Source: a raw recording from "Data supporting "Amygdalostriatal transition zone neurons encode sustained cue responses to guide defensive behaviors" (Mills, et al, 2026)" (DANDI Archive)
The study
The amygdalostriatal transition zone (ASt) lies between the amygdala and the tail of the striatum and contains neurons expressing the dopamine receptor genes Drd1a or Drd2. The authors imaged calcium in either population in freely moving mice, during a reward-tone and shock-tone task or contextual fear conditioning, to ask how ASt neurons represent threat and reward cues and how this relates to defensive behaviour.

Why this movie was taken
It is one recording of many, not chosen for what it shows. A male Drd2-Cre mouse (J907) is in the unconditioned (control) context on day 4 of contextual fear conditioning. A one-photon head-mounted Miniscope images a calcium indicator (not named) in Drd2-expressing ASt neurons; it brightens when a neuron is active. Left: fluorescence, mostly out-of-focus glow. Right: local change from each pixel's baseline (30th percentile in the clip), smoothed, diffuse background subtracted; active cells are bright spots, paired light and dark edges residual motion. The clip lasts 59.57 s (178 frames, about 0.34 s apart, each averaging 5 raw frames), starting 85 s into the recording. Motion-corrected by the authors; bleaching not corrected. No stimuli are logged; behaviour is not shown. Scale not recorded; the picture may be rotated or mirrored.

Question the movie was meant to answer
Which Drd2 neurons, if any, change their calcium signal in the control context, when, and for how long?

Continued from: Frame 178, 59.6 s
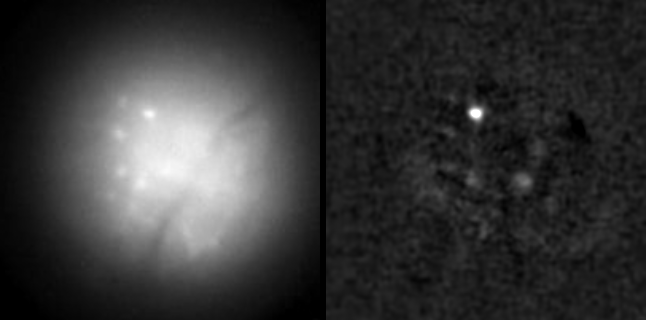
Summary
Drd2-expressing ASt neurons probably resemble striatal indirect-pathway cells, held quiet until strong excitation makes them fire. Spiking admits calcium, which is cleared over the following seconds. Here, small and changing sets of cells were active, and several fired more than once.

The band-end neuron was raised at the start, brightened again near 2.7, 6.1 and 11.8 s, and was active from about 25 to 37 s. A mid-field neuron fired at 1.0 s and again at 37.7 s; a close neighbour burst at 8.1 s and cleared by 14 s. In the pair beyond the vessel-like band, the rounder cell fired at 2.4, 11.1, 30–31 and 51.2 s, its elongated partner only at 2.4 and 28–31 s. A slow peripheral cell rose at 10–11 s. A cluster neuron fired at 16.5 s, and two neurons across the band at 17.5 s, one of them again at 19.9 s. A second cluster neuron was active at about 21–28 s and 47–59.6 s, at the same position. Another neuron burst at 35.7 s, before a near-silence around 40 s, and one fired briefly at 47.1 s. Tissue movement, focus or vessel changes repeatedly altered the background.

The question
The movie answers this partly. Several Drd2 neurons clearly changed calcium in the control context. The best cases are the mid-field cell (1.0 and 37.7 s), its neighbour (8.1–14.1 s), the rounder pair cell (four bursts of about one and a half to three seconds), the second cluster neuron (21.2–26.9 s and 47.1–59.6 s), the band-end neuron (25–37 s) and the 35.7 s burst (about two seconds). Transients lasted from about one and a half to over ten seconds, but calcium duration is not spiking duration. Onsets within one frame were common, so many bursts probably began abruptly.

Weak spots and haze are uncertain, especially near 21–23 and 45–47 s, when movement was strong. The rounded body at 59.6 s has no recorded decay. Without behaviour or a conditioned-context comparison, the movie cannot say what drove firing or whether it relates to threat.

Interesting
First, the band-end and second cluster neurons stayed active for many seconds, while the rounder pair cell halved its signal in about 0.7 s after every burst. Persistent input or higher excitability could explain the long signals; slow calcium clearance could too. The durations are fairly secure, the cause is not. Electrophysiology with calcium imaging of the same cells would separate continued spiking from buffering. At 59.6 s the band-end neuron's position is dark: its baseline may include earlier activity, so true rest lies lower, though movement could also explain it.

Second, the neighbouring pair was co-active twice, yet the rounder cell also fired twice alone, so any shared excitation is only partial. My confidence is low, since two shared episodes could be chance and scattered light could link their signals. In striatum, nearby spiny neurons are co-active more than distant ones [PMC12844889]. Testing correlations over long recordings against shuffled data, with two-photon imaging, would help.

Third, the band darkened reversibly at about 18, 27, 32 and 48 s. Its brightness followed that of the whole field but not sideways tissue shifts, which favours blood absorption, a known contaminant of such recordings [PMC12119086], or focus shifts over lateral movement. The darkening itself is clear. A calcium-independent reference channel, labelled plasma and an accelerometer would distinguish these.

